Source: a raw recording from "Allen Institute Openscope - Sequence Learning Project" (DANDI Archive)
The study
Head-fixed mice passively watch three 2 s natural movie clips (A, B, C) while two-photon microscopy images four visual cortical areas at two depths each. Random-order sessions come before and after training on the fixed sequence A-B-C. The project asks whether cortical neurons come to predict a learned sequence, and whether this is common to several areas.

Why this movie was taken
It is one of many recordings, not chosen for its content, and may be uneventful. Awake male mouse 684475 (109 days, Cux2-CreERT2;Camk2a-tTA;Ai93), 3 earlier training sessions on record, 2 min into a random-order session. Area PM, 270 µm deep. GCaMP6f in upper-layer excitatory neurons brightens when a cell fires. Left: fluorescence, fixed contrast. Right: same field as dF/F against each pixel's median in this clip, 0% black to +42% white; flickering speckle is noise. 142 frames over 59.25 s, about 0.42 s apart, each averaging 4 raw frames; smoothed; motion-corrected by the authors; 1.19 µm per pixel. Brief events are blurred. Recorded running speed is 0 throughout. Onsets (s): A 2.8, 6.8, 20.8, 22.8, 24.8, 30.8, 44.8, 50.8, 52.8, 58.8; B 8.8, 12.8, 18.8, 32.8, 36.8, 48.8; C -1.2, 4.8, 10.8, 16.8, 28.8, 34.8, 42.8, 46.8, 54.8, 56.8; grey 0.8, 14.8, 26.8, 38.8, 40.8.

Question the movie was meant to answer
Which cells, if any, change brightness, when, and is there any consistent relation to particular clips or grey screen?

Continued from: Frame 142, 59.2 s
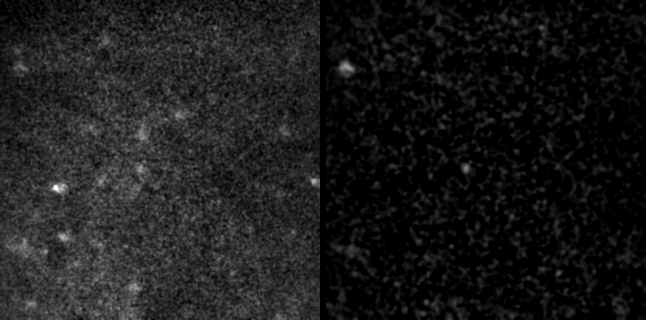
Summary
In these upper-layer PM excitatory neurons, spikes admit calcium and GCaMP6f brightens, then fades as calcium is cleared. Over the minute, small and changing sets of cells fired while most of the population stayed quiet. Many events faded within about a second, such as the left-margin burst at 46.2 s. Others built up or persisted: a central cell intensified to a peak at 22.3 s, and the right-edge cell was active from about 28 s past 34.5 s, through grey, C, A and into B, in at least two bouts. From 40.8 s, around a grey-to-grey boundary, several somata, one neuron's dendrites and the field's background brightened, peaking at 41.2 s and fading unevenly by 42.0 s. The field did not move sideways, so a shared calcium event is likelier than a shift. Sparse firing then resumed; at 59.2 s two cells active before A were still raised.

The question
Partly answered. Many cells changed brightness, and a few leaned toward one clip. A cell cut by the lower edge was active about 1–1.8 s into eight of ten C's (0.0, 5.9, 11.8, 18.1, 30.3, 36.6, 43.7, 47.9 s), but not the last two, and fired strongly at 40.8 s in grey. A small upper-left cell fired 0.4–0.8 s into five of the nine C's sampled then (5.5, 17.6, 29.4, 43.3, 47.5 s), otherwise clearly only in one B (19.8 s). An upper-right cell was active in five of six B's, one weakly, but also in grey, A and C. A cell near the centre rose 1.0–1.4 s into five of nine A's, but also in grey and C. None is established: across all cells and clips, the strongest preference is no larger than shuffled clip labels often give (p about 0.3). In a minute of the same plane a day earlier, the lower-edge cell fired strongly in one C of six and also in A's, and the small upper-left cell in one C and one B. Slow sampling and few repeats could hide or mimic weak preferences.

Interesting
1. Two upper-left neighbours about 17 µm apart often fired together in C, yet separated at 41.2 s and 47.5 s. They may share visual input but not brain-state drive. Confidence is moderate that they are two cells and low that either is tuned to C. Separate their full-rate traces and average over every C in the session, with the lower-edge cell.

2. Fine processes lost signal before their somata (41.2–42.0 and 42.4–43.3 s): one dendrite fell from 16% to 4% dF/F while its soma stayed near the display limit. Spikes may invade dendrites, whose high surface-to-volume ratio speeds clearance. Confidence is moderate, because weak signals sink into noise sooner and saturation hides the soma's decay. Paired soma and dendrite imaging at full rate, with a calcium-insensitive red marker, would test this.

3. Cells and background brightened together at 41.2 s in grey without recorded running. Brief arousal is one explanation. Interictal-like events were seen in 1 of 7 mice of a related Cux2;Ai93 genotype [PMC5604087], but those recur about every ten seconds or faster, and this happened once. Confidence in the cause is low. Check pupil, face movement and the simultaneously imaged planes for matching events.

